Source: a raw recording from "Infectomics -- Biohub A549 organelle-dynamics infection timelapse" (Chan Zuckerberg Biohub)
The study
Live A549 human lung adenocarcinoma cells carrying fluorescent reporters are filmed by combined label-free and light-sheet fluorescence microscopy (Mantis) in three conditions: uninfected, dengue virus (MOI 5) and Zika virus (MOI 5), with 81 fields per condition.

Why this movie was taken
It is one field of the uninfected control, well B2 (no virus or vehicle added), from a systematic collection; nobody chose it for what it shows, and it may be uneventful. Left panel: fluorescence, green = CAAX-mScarlet (plasma membrane), magenta = H2B-IFP (nucleus). Right panel: label-free phase of the same field, one plane. 0.260 µm per pixel; 11 frames, 120 min apart, from 5 h to 25 h after the other wells were infected (taking the archive's 'hours post perturbation' as the first frame). Fluorescence is a projection that may not span the cells' whole depth, shown at gamma 0.7 with fixed contrast; the brightest parts can saturate. Bleaching, drift and focus are not corrected. Fields of one well may overlap, so they are not independent replicates.

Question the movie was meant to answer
How do the shape, position, number, membrane and nuclei of uninfected A549 cells behave over these 20 h, as a reference for the infected wells?

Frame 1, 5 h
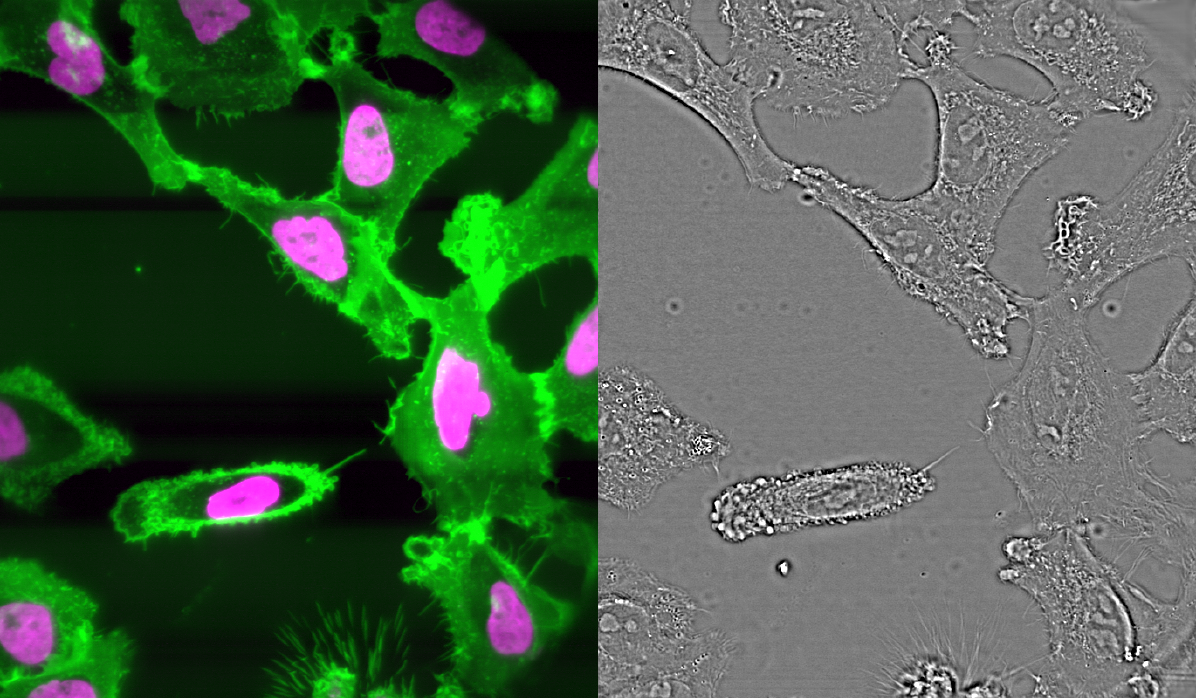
These are A549 cells, a lung adenocarcinoma line of alveolar epithelial origin, adhering and crawling at low density. CAAX-mScarlet is held in the inner leaflet of the plasma membrane by its lipid tail, so it outlines ruffles, filopodia and retracting tails, while H2B-IFP sits in nucleosomes and reports nuclear shape and chromatin condensation. Other A549 work shows cells that keep contacts yet migrate readily and divide about once a day, so 20 h could include division. With no virus added, the field sets the baseline of movement, division and death against which dengue or Zika effects can be judged.

The cells are now mostly spread and in interphase: their chromatin is uncondensed, and gaps in H2B match nucleoli seen in phase. Neighbours form a loose chain around open substrate, joined by narrow extensions. Dense, folded membrane caps several cell ends, probably ruffles or retracting edges. One isolated, elongated cell has a knobbly surface and a single thin process, so it is probably less firmly spread. At the lower edge, two rounded bodies sit side by side amid radial fibres, each with its own faint H2B patch, about 12 µm apart. They are probably sister cells just past anaphase, still held by the retraction fibres left as their mother rounded; the frame cuts them off, so two adjacent rounding cells cannot be excluded. One nucleus carries a side lobe and one at the upper left is bilobed, showing that irregular nuclei occur without infection.

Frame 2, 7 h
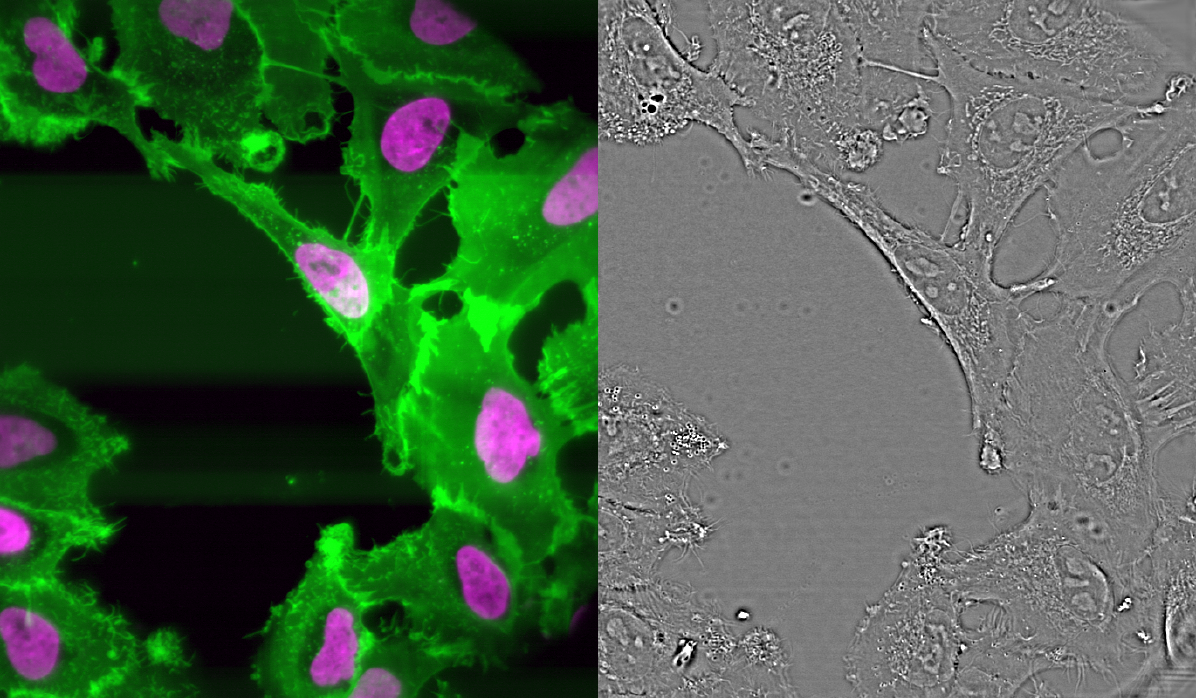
The cells keep spreading, crawling and remodelling contacts without infection. The two rounded bodies at the lower edge have respread as daughter cells: two small nuclei, about 14 µm apart, now lie side by side in spread cytoplasm, and the radial fibres, which usually guide respreading after mitosis (PMC7614879), are gone. Two H2B patches before and two uncondensed nuclei now favour a completed mitosis over detachment, although the frame edge hid most of the dividing pair.

The isolated elongated cell has left the open substrate. It may have crawled to the left-hand group, where an extra nucleus with similarly strong H2B now appears, which would need about 60 µm in 2 h; detachment is equally untested at this interval.

Along the gap, one chain cell has stretched into a long, smooth concave edge, probably under actomyosin tension between its adhesions. To its right, a cell has advanced and flattened, replacing a folded membrane cap with broad lamella. The lobed nucleus now shows only a shallow bulge, so its shape is changeable, or it has rotated.

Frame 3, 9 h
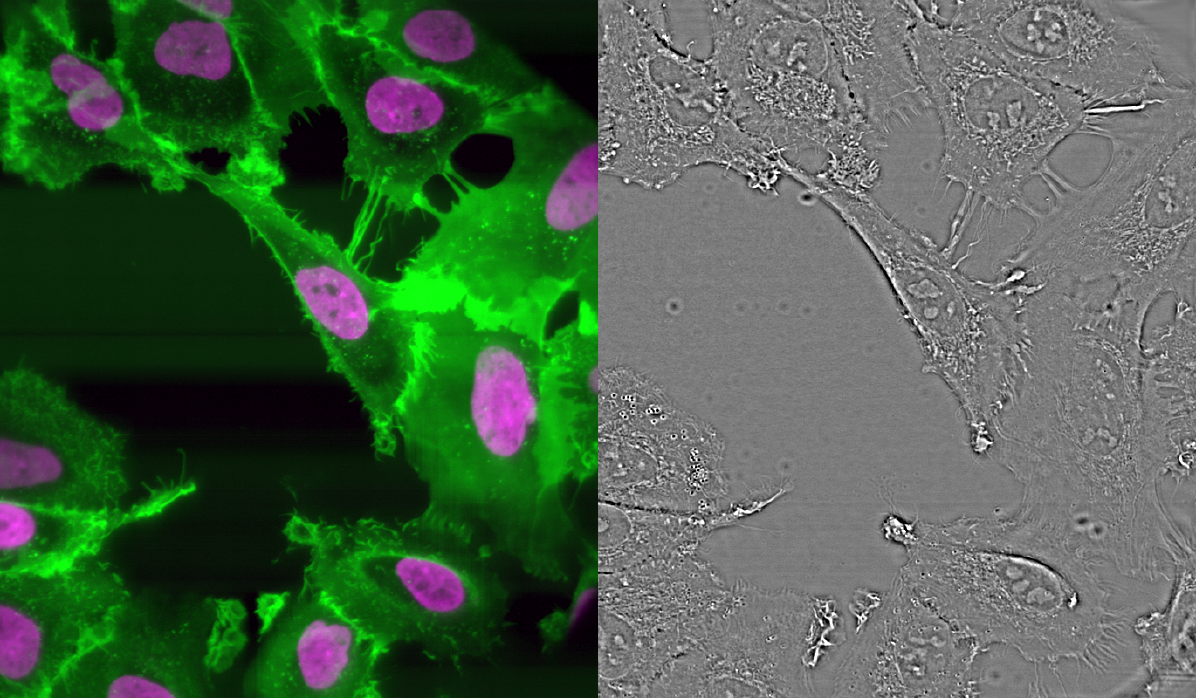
The cells are still exchanging adhesions while migrating, some letting go as others spread. The upper cell whose broad process reached the chain cell has pulled it back. It leaves a few thin membrane tethers, probably retraction fibres held by surviving adhesions while actomyosin drew in the cell body. The CAAX haze over the chain cell's nucleus has gone too, as expected if that process had overlapped it. The chain cell has widened its lower part, and its free edge is straighter, so tension along it may have eased.

The right-hand neighbours have closed much of the gap between them. Below, one nucleus has shifted about 13 µm toward the open space as a gap with fringing fibres opened behind its cell, consistent with rear retraction. A left-hand cell now has a narrow process on bare substrate, and folded membrane marks the facing lower edges.

One of the two daughter nuclei at the lower edge is no longer visible, probably because that cell has moved out of view; its sister remains, spread, with a slightly uneven nucleus. Visible nuclei remain uncondensed, with no clear mitosis or death.

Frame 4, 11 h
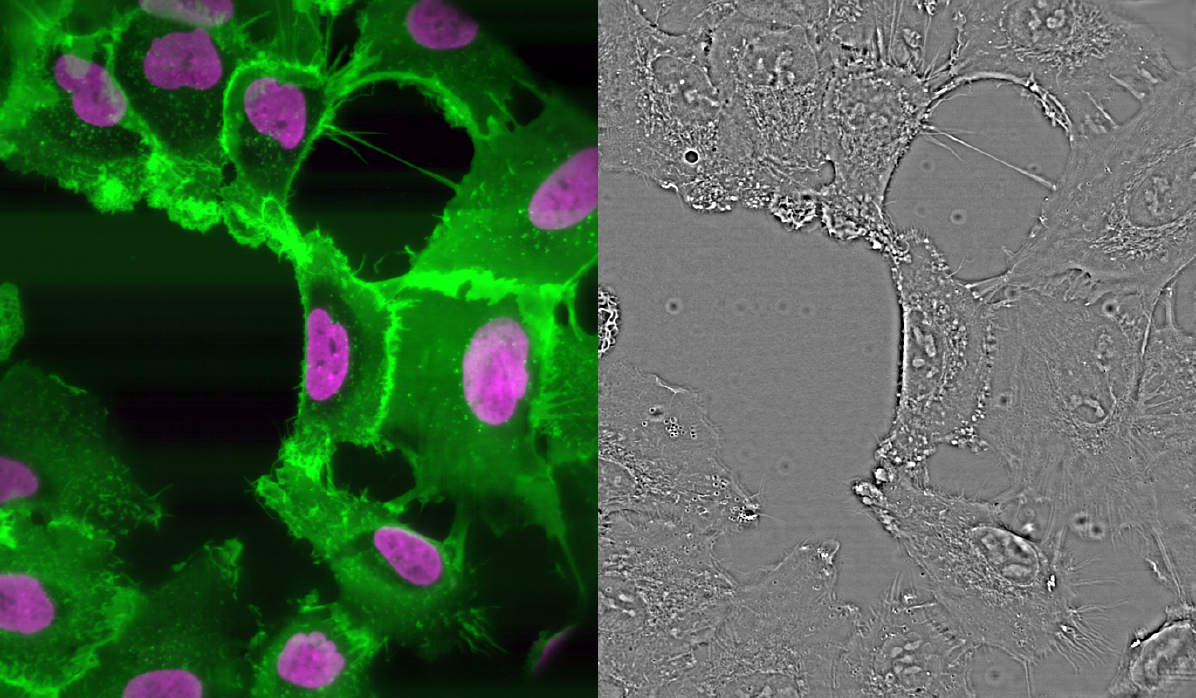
The upper cell has finished letting go of its right-hand neighbours and migrated into the left-hand group, its nucleus shifting by roughly 33 µm. Bare substrate and a few long fibres mark its former path, supporting the earlier reading of retraction. Its new side-by-side position, with CAAX-rich borders, suggests fresh contacts, though membrane overlap alone does not show mature junctions.

The chain cell has drawn in its long upper arm and become compact. Its nucleus has turned parallel to the straight free edge and gained a notch, probably because cortical tension and cytoskeletal links reoriented and deformed it. The cell below has advanced to meet its lower end, so the chain still bounds the open space with different partners.

The daughter nucleus left at the lower edge is now scalloped, but its H2B shows no mitotic chromosomes. A granular, CAAX-positive body has appeared at the left edge and could be a dividing or detaching cell. At the lower right a thick-edged cell shows a nuclear outline in phase and a smooth strip of H2B cut off by the dark corner of the field, so it is probably an interphase cell with a retracted edge rather than a rounded one.

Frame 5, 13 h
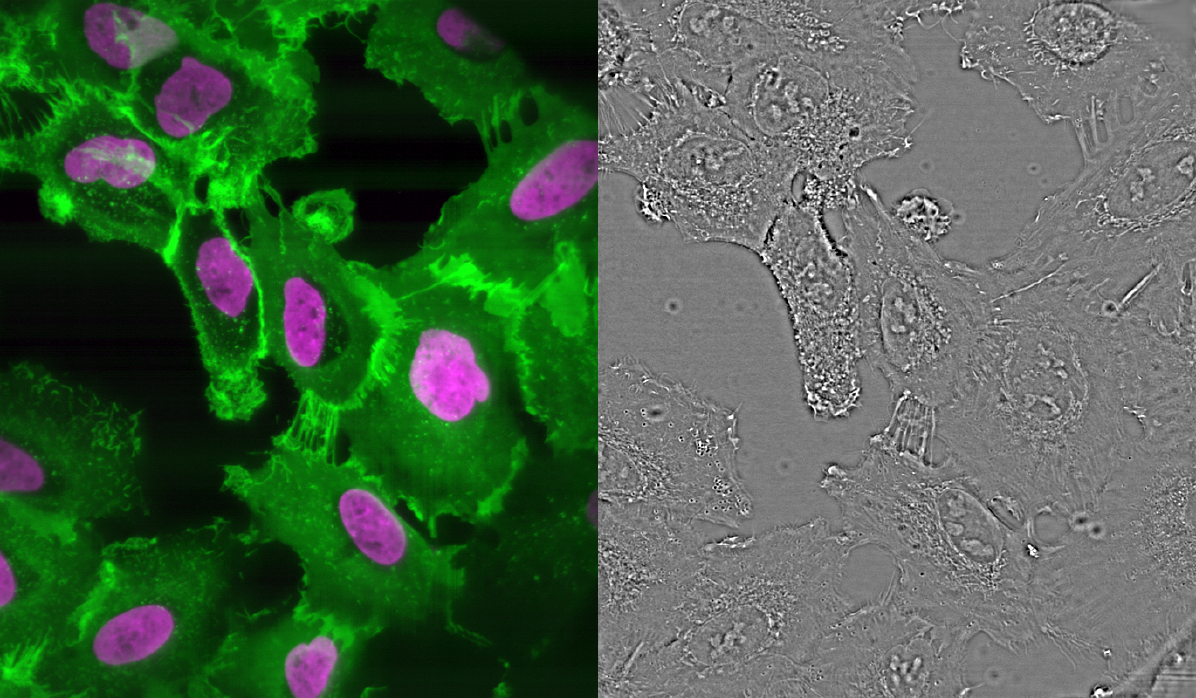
The cells are swapping neighbours by quick, one-sided migration. The upper cell that had tucked into the left-hand group has probably crawled out along the chain cell, its nucleus moving about 45 µm. It is now long and narrow with folded membrane at its advancing end, probably a ruffling front, so its contacts in the group were transient. Two-hour gaps make that identity likely but not certain.

The chain cell, still carrying its notched nucleus, has drawn back from the cell below, leaving parallel strands between them, probably retraction fibres or stretched adhesions. Its right-hand neighbour has shifted toward it, and that neighbour's nucleus now bulges sideways. The CAAX-rich arch over the upper gap has gone, opening the space.

A granular, CAAX-rich body without visible H2B has appeared beside the chain cell, perhaps a shed fragment or debris from a dead cell. The scalloped nucleus remains lobed but without mitotic chromosomes, arguing against imminent division.

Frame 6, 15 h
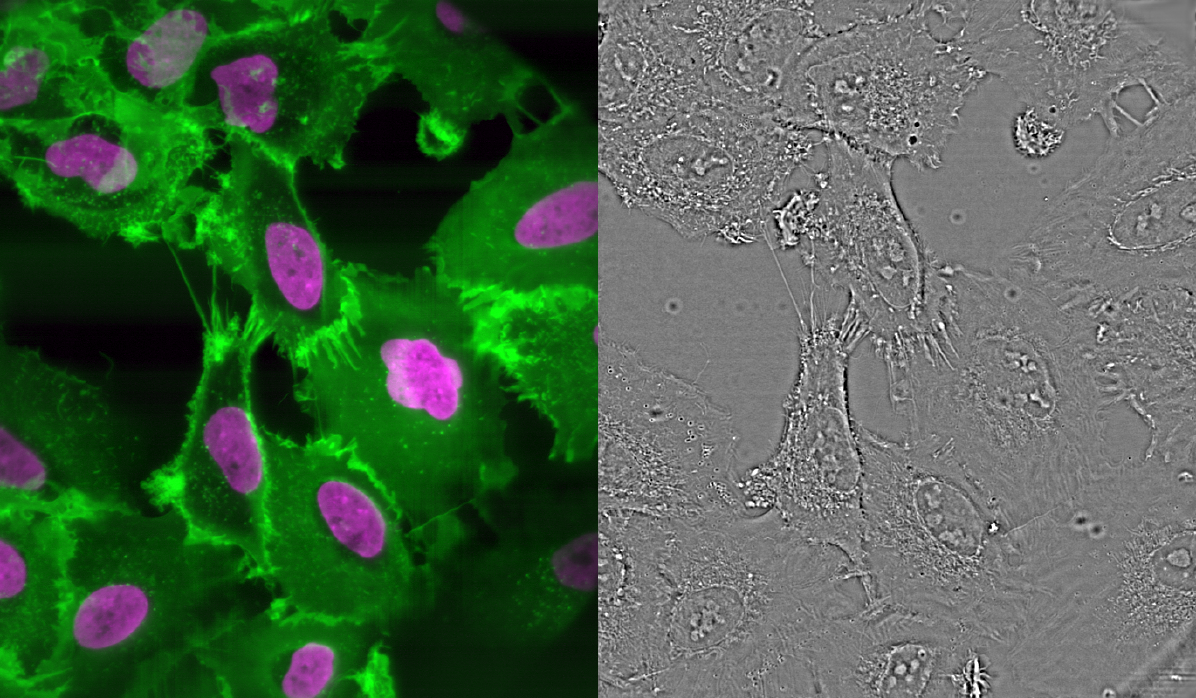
The long, narrow cell has most likely crossed the open space: its nucleus sits about 45 µm further along, and its front now meets the lower cells. That is roughly 22 µm/h, fast and directional. Two long tethers still run back to the left-hand group, as expected of retraction fibres held by old adhesions while the body pulled forward, which supports the 13 h reading of its ruffling front.

The chain cell has probably moved the opposite way, its nucleus shifting about 15 µm toward the upper group. The strands to the cell below are gone, and finger-like fibres trail from its rear over its right-hand neighbour. Its nucleus has lost the notch, so that deformation was reversible. The neighbour's nucleus, by contrast, has gained several lobes without mitotic condensation, perhaps from cytoskeletal forces.

The granular, H2B-negative body lies about 40 µm away, suggesting loosely attached debris, perhaps carried by a cell. No division is visible.

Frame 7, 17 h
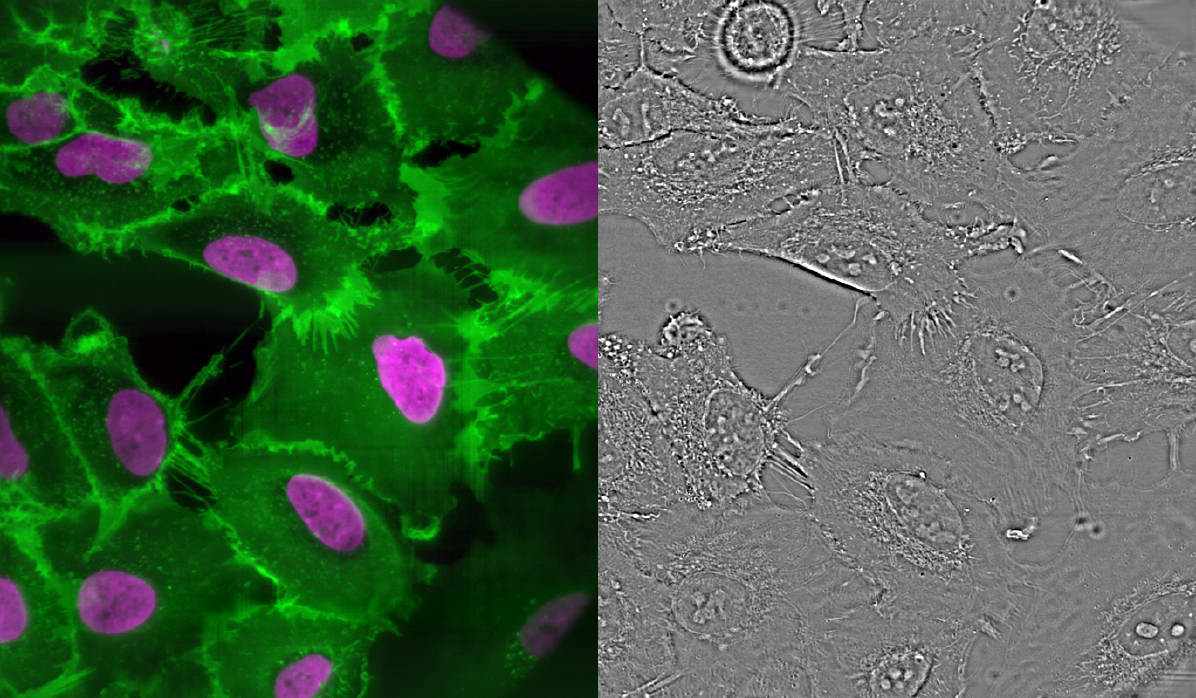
One cell in the upper left group has rounded up. The flat interphase nucleus there at 15 h is gone, and phase shows a sphere ringed by radial CAAX-positive fibres, probably retraction fibres still anchored to the substrate. Cortical tension in mitosis would produce this, but the fibres alone do not decide it: in HeLa cells, interphase cells rounding as they detach leave retraction fibres too (PMC10165398). Only traces of H2B show beneath it, probably because the chromatin has risen beyond the projected depth, so mitosis is unproven.

The upper open space has nearly closed as neighbours spread into it, leaving small slits bridged by thin fibres. The chain cell has turned, its nucleus swinging by roughly half a right angle, and now joins this sheet, with a smooth edge along the remaining gap.

The cell that crossed the gap has continued toward the lower left group, its nucleus moving about 26 µm and fibres trailing behind, so its contact with the lower cells was brief. The right-hand neighbour's nucleus has lost most lobes, again showing reversible deformation.

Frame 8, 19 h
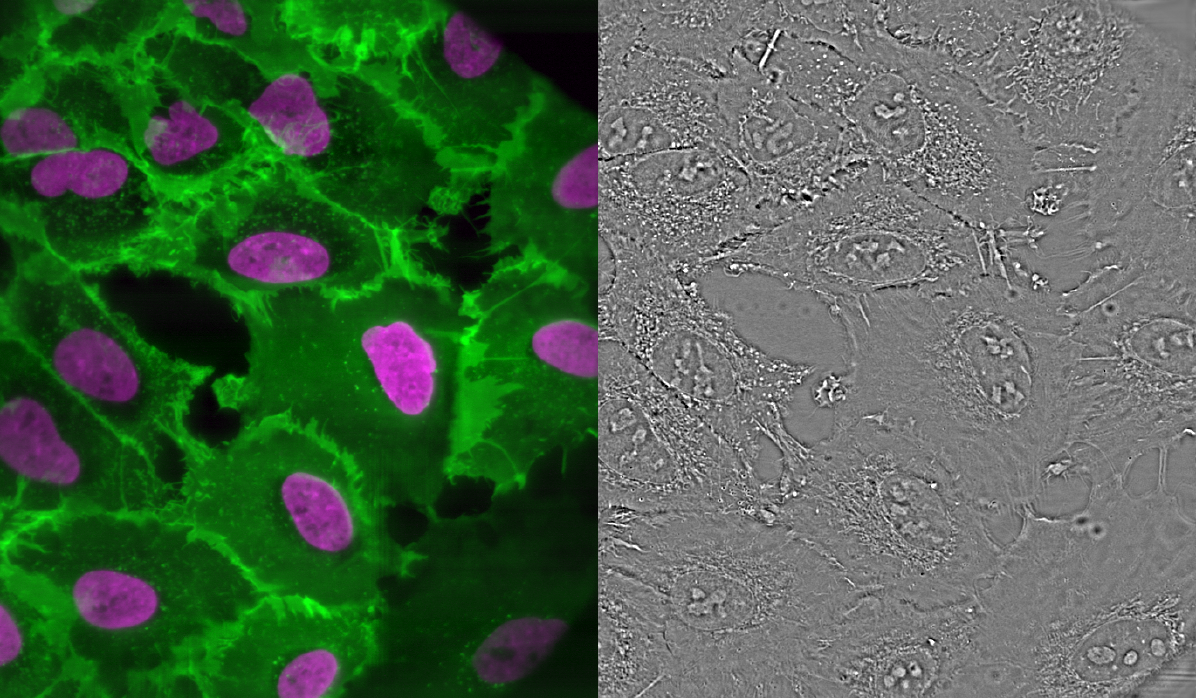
The cell that had rounded up has respread, most likely after dividing. The sphere and its radial fibres are gone, and two nuclei that were not visible at 17 h now flank its former site, about 33 µm apart: one at the top edge and one about 26 µm below the site in spread cytoplasm. The lower one is uncondensed but deeply lobed, as can follow uneven nuclear reassembly or crowding. Since anaphase fell between frames, respreading without division or entry of a neighbour remains possible.

The left-hand cells have joined across the open space, leaving an enclosed hole. The cell that crossed the gap has turned back, its nucleus moving about 20 µm toward the upper group, and its trailing fibres are gone. The chain cell's nucleus has shifted only about 7 µm as its lamella replaced the trailing fibres with a broad border, so crowding may be slowing it. Elsewhere, a gap has reopened at its right with fibres and a granular, H2B-negative body, so closure is reversible. The bilobed nucleus in the upper left group keeps its waist, as it has since the start, without condensation.

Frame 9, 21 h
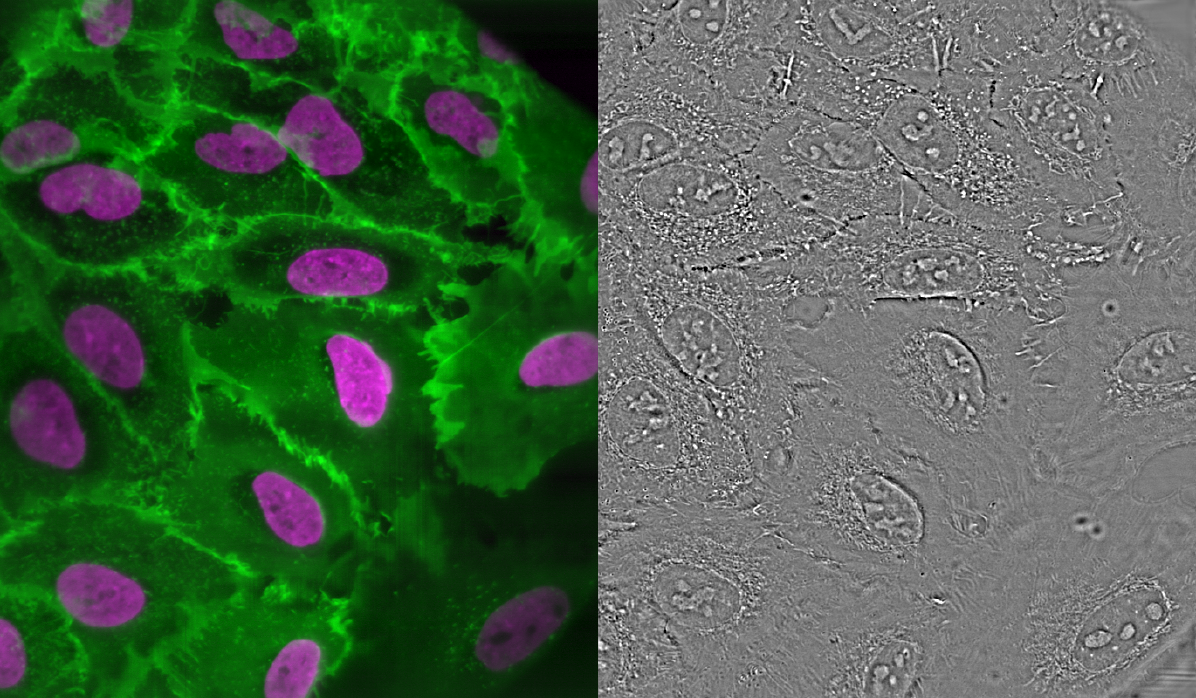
The sheet is closing without any new rounding or visible mitosis. Cells on both sides have spread into the enclosed hole, about 50 µm long at 19 h, leaving only a remnant about 9 µm across. The right-hand neighbour supplied much of the cover: its lamella advanced and its nucleus followed by about 12 µm. Actin-driven crawling is the likely mechanism; a contractile ring is neither shown nor excluded.

The chain cell slid about 16 µm rightward between its neighbours, staying elongated, so the crowding I suggested at 19 h is not holding it. The far-right cell now has a broad lamella with a ragged, CAAX-rich border, which probably overlaps its neighbour.

In the upper group, the presumed daughter nucleus has moved about 17 µm and elongated but stays scalloped along one side, and the bilobed nucleus keeps its notch, so these two irregular outlines have outlasted the interval. Two nuclei cut by the top edge at 19 h, one of them the other presumed daughter, have moved about 10 µm into view, a small immigration. The granular body beside the hole is gone, perhaps displaced or engulfed.

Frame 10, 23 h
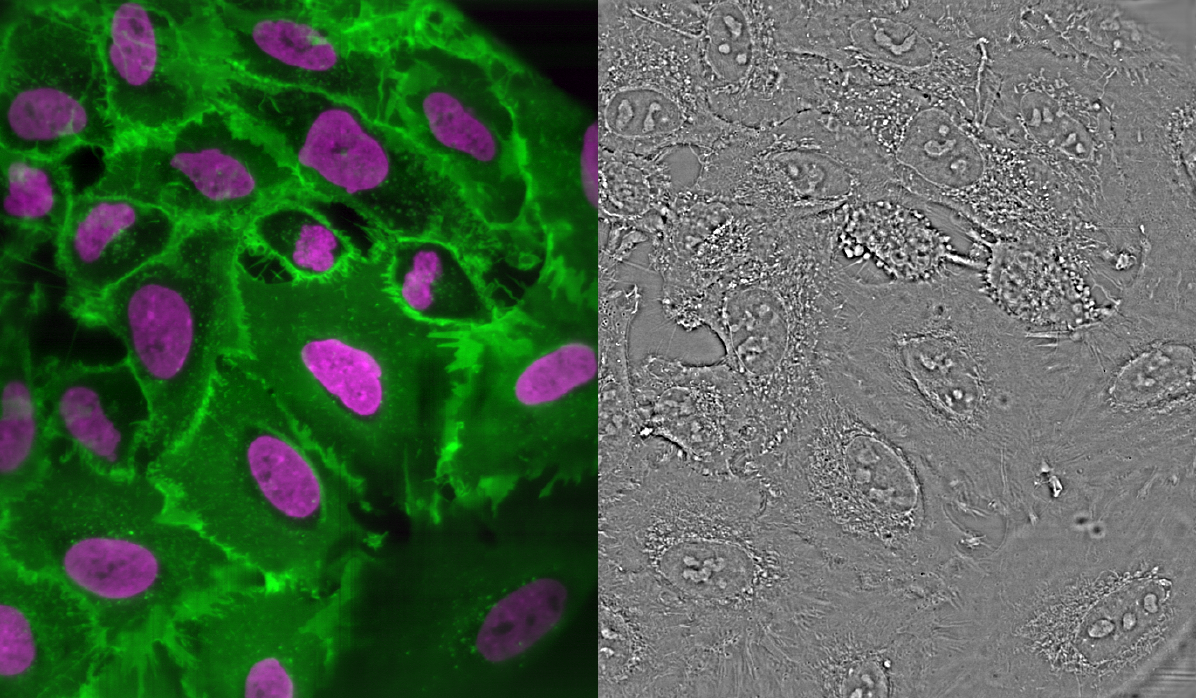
Three cells have divided within this one 2 h interval, the clearest proliferation in this field so far. The chain cell, with one elongated nucleus and visible nucleoli at 21 h, has been replaced by two compact cells, each with a small, dense, lumpy nucleus, about 29 µm apart. Phase shows thin strands joining them, probably an intercellular bridge, though retraction fibres could look similar. Separated, still-compact chromatin suggests late telophase or early G1, so rounding and anaphase fell between frames. Completion of abscission cannot be judged.

At the left, two more mothers have each given way to a pair: the bilobed nucleus of the upper group is replaced by two small ones about 21 µm apart, and a large oval nucleus below it by two about 19 µm apart. In both cases the daughters' areas are about half the mother's and their H2B signals are each about half of hers, as expected when replicated chromatin is shared equally. These left-hand daughters are already flatter than the chain cell's, so they probably divided earlier in the interval; their indented nuclei probably reflect reassembly as much as crowding.

Bare spaces have reopened between the left-hand pairs and beside the chain cell's daughters, probably because rounding withdrew the mothers' lamellae. Local gaps alone would be poor evidence of infection damage.

